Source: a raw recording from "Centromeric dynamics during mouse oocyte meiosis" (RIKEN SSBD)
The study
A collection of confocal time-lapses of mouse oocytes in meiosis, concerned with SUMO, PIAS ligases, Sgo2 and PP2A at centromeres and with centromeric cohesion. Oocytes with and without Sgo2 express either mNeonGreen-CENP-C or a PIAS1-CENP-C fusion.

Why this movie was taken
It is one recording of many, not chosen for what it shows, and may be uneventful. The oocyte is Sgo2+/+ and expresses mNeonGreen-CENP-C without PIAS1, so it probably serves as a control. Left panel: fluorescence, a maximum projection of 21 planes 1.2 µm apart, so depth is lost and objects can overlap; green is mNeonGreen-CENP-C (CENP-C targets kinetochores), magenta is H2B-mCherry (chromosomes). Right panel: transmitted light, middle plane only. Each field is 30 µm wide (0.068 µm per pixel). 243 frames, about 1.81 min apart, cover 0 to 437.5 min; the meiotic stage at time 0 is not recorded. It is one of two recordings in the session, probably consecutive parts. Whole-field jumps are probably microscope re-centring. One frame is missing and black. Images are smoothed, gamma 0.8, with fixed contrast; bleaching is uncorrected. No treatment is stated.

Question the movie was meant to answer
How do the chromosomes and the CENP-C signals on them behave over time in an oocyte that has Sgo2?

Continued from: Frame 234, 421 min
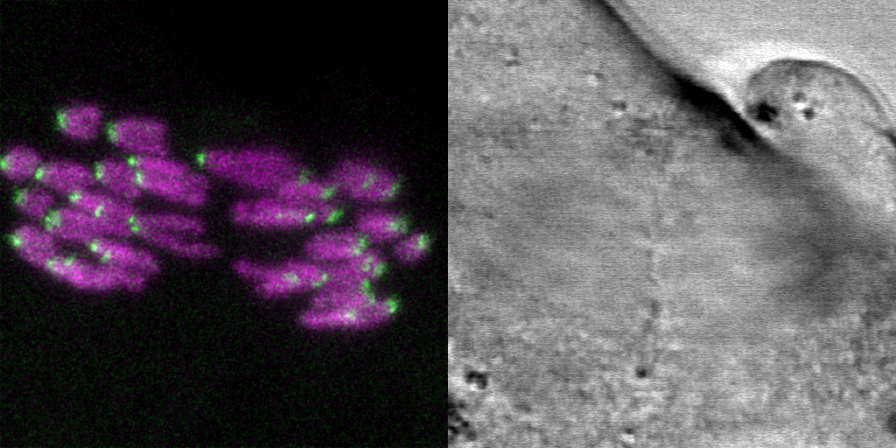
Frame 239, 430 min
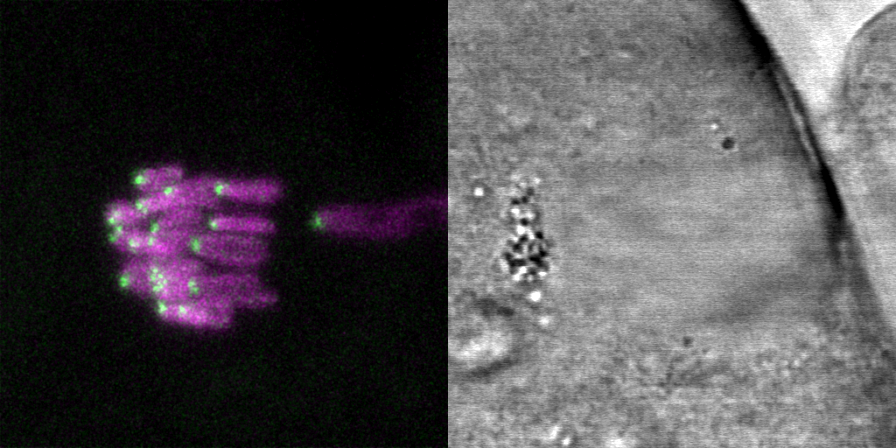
The oocyte completes most of its homologue separation, apparently by driving one set into a forming polar body. The main gap between the sets widens from about 1 µm at 421 min to 11 µm at 428 min, probably through spindle elongation, after which the outer set largely leaves the field. The retained set draws in from about 14.5 to 12 µm deep, its CENP-C still leading.

The lagging body stretches: its end CENP-C foci move from about 7 to over 10 µm apart by 428 min, joined by dim, continuous H2B. This favours a late-resolving bivalent over chance overlap, although the link's cause is unknown.

At 427 min a cortical notch meets the equatorial granular line, probably a cleavage furrow, and the lagging body still spans this region.

Several retained chromosomes show two arms behind shared CENP-C, consistent with protected sister centromeres. Two slim neighbouring rods with one focus each move about 2.4 µm apart. Each carries nearly as much CENP-C as a resolved sister pair, and its H2B is brighter than a single arm, so they are more likely sister pairs seen edge-on than prematurely separated sisters, which the projection still cannot exclude.

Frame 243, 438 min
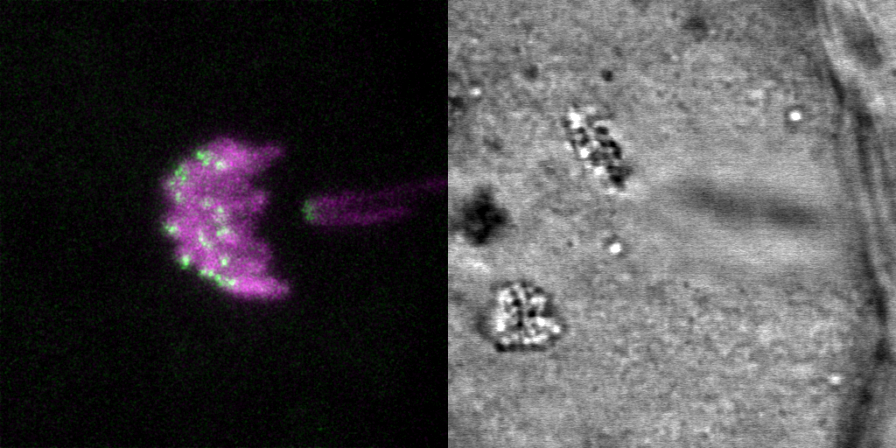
The oocyte is in late anaphase to telophase I, packing its retained chromosomes into one compact set. Between 430 and 438 min the set shrinks from about 12 to 8.5 µm along the axis and becomes a crescent, with most CENP-C foci on or near its convex poleward face. The two slim rods catch up: their foci trail the leading edge by about 7 µm at first, but by only 3-4 µm at the end. Shortening kinetochore fibres probably draw them in. Both join the same set, which does not establish whether they were separated sisters.

The lagging body is not resolved. Its visible CENP-C focus closes from about 14 to 10 µm behind the leading edge and dims, while its H2B splits into two parallel strands, one leaving the field and apparently crossing the oocyte boundary in projection. Released sister arms would fit, but its outer end is unseen.

The recording ends without chromosome decondensation, as expected before meiosis II. Several close CENP-C pairs fit Sgo2 protection without proving it.

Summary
In meiosis I, spindle microtubules pull homologous kinetochores toward opposite poles while crossovers and arm cohesin hold each bivalent together. At anaphase, separase normally cuts arm cohesin, while Sgo2-PP2A protects the centromeres.

This oocyte begins in prometaphase I, with condensed bivalents carrying CENP-C at opposite ends and about 40 foci in all, as 20 bivalents with fused sister kinetochores would give. They probably come under more tension by about 49 min and form a loose, metaphase I-like belt by 119-137 min. For over four hours the bivalents rock, jut out and regroup as the spindle turns, but the belt stays roughly 9-14 µm deep. The belt tends to look thick when the presumed poles look close together and thin when they look far apart, so much of this change is probably the spindle tilting in depth.

The chromosomes begin to spread along the axis at 412-414 min, and homologues clearly separate by 421 min. Sister kinetochores become resolved as close pairs at the same time. The cortex bulges from 414 min, and a furrow probably appears at 427 min as one set moves toward a forming polar body. By 438 min the retained set is a compact crescent, but one body still lags behind it toward the equator.

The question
The movie answers it partly. Chromosome behaviour is clear: bivalents stay joined under tension until about 410 min (0, 81, 331 and 405 min), then homologues separate, mostly with CENP-C leading (414-430 min). CENP-C stays as about 40 discrete foci until anaphase, rises to about 60 by 419-421 min as sister kinetochores resolve about 0.6 µm apart, and ends mainly on the poleward face of the retained set (438 min).

Sister protection is supported but not proved. The paired foci travel to one pole together, and paired arms trail behind shared foci (421-438 min), which fits sisters held at centromeres. Projection overlap prevents a full count, and two slim rods are probably, but not certainly, edge-on sister pairs. The recording also stops about 25 min after anaphase begins, before sisters would be tested. In a Sgo2-/- recording of the same study, homologues also separate, with sister kinetochores likewise resolving, and more than two hours later the chromosomes lie scattered as small bodies like single chromatids. This movie cannot make that comparison, and one oocyte cannot show what Sgo2 contributes.

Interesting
1. One body lags at the equator, its end CENP-C foci moving from about 6 to over 10 µm apart while dim H2B still joins them. It could be a bivalent with residual arm cohesin or DNA entanglement. I am fairly confident that it lags, but unsure why. Z-stacks, Rec8 staining and topoisomerase II inhibition could test this.

2. Diffuse mNeonGreen patches, probably at the spindle poles, often look like arcs or rings and fade from 409-410 min, just before the chromosomes spread. Similar patches appear in other recordings of the study, with and without Sgo2. Surplus CENP-C might bind pole material that reorganizes as anaphase begins. The timing is clear, but the pole identity is only probable. Co-imaging pericentrin and tubulin, with mNeonGreen-only controls, would help.

3. The cortex bulges as chromosomes first spread, although no pole had visibly approached it beforehand. In mouse oocytes, protrusion starts only after anaphase onset, when Cdk1 inactivation triggers actin that drives the spindle into the cortex, and this late migration can make up for failed earlier migration [PMC6168559]. That may be happening here, or migration in depth may have been missed. Confidence is moderate for the timing and low for the cause. Whole-oocyte 3D imaging of actin and spindle, with formin or Cdk1 inhibition, could separate these.

